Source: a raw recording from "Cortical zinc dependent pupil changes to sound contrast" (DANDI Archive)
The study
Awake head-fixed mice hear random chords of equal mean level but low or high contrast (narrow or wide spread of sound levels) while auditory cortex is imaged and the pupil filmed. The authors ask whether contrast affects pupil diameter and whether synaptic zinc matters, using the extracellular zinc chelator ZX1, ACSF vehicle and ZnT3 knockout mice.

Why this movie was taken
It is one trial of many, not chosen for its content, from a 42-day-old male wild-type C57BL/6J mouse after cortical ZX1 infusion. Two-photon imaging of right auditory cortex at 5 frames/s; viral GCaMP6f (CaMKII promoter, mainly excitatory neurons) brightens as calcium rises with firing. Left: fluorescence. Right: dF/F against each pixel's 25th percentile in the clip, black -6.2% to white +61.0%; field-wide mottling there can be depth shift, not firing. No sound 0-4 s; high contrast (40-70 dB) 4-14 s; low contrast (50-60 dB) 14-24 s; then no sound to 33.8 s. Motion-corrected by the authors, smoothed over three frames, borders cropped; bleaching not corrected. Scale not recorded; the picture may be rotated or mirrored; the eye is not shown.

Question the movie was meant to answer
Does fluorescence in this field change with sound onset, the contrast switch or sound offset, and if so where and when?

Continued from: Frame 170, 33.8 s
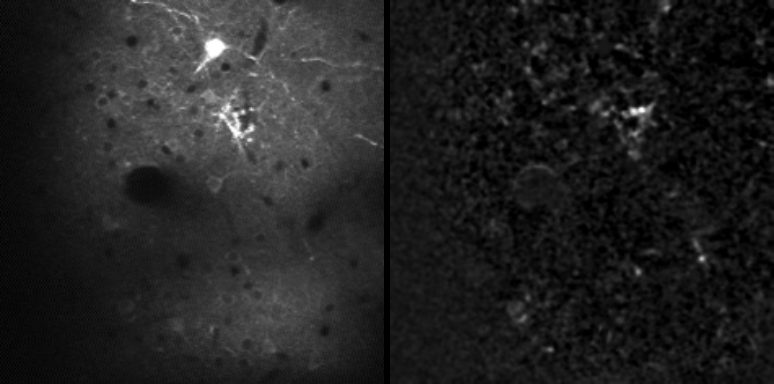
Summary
Excitatory neurons in this auditory cortex carry GCaMP6f. Spikes and synaptic input let calcium in, the sensor brightens, and pumps then clear the calcium. Cell-body activity was sparse. One neuron beside the large vessel probably fired before sound (1.0 to 2.6 s). A distant neuron fired at 11.8 to 12.8 s and again, more weakly, in silence near 31.2 s. A probable pyramidal neuron was faintly active at 19.6 to 21.4 s, another neuron at 26.2 and 33.4 s, and a compact structure flared at 27.4 to 28.4 s. Single processes also brightened separately, notably at 19.2 to 19.4 s.

The neuropil had brief field-wide peaks, by far the largest at 12.0 s (about 8%), with smaller ones after onset (5% at 4.6 s), at 18.4 s and at offset (5 to 6% at 24.0 s). The tissue also moved in depth: unrelated neurites sharpened together amid mottling at 7.6, 14.6, 18.8 and 21.4 s. That signature was weak or absent at 4.0 to 4.6, 12.0 and 24.0 s.

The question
Fluorescence does change at sound onset and offset, but modestly, and one trial cannot prove that sound caused it. At onset, two short processes rose in the 4.0 s frame and were gone by 5.2 s, and the neuropil climbed from 2 to 5% by 4.6 s, after a smaller lift at 3.0 s. At offset, the neuropil jumped across the field from 2 to 5 to 6% between 23.6 and 24.0 s, and distant puncta rose with it. Five other trials, from different mice, also brightened around 24 s, and both others that began with high contrast brightened at 4 s, so sound is the likelier cause. Movement contaminates some of those trials.

At the switch there was no clear shared response: the neuropil was already climbing from 13.4 s, and movement obscures 14.6 s. The two other high-to-low trials also changed little there. One spot beyond the puncta rose at 14.2 s and stayed raised until about 23.2 s, the only candidate found. Bursts at 12.0 s and in silence (27.8, 31.4 and 33.4 s) show that similar events arise without a transition. The recorded pupil averaged 99% before sound, 109% at 4 to 6 s, 98 to 100% around the switch and 114% at 22 to 24 s, so arousal could contribute at onset and offset. Contrast gain and ZX1 cannot be judged from this trial.

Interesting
1. A spot beside the large vessel rose at 4.0 to 4.2 s, stayed mostly 20 to 50% above baseline during sound, and was at baseline from 25.0 s to the end. It may be one sound-driven dendrite or bouton. My confidence is moderate to low, because it dipped at 12 to 13.4 s and with depth shifts, and began to fall at 23.4 s. The same spot should follow sound across repeated trials, and a calcium-insensitive fluorophore would expose displacement.

2. The compact body beside the puncta stayed raised for over ten seconds from 23 s, with peaks near 24.4 and 31.4 s. It could be a damaged neuron handling calcium poorly, less likely a glial cell, or a displaced structure. My confidence in calcium is low. A second fluorophore, a z-stack and later histology would separate these.

3. Offset produced a field-wide rise without the movement signature. Offset responses are known in awake mouse auditory cortex (PMC8057817), but quiet sounds can also trigger whisker twitches followed by pupil dilation (PMC13326863). Averaging many trials aligned to offset, with and without twitches, would tell them apart.

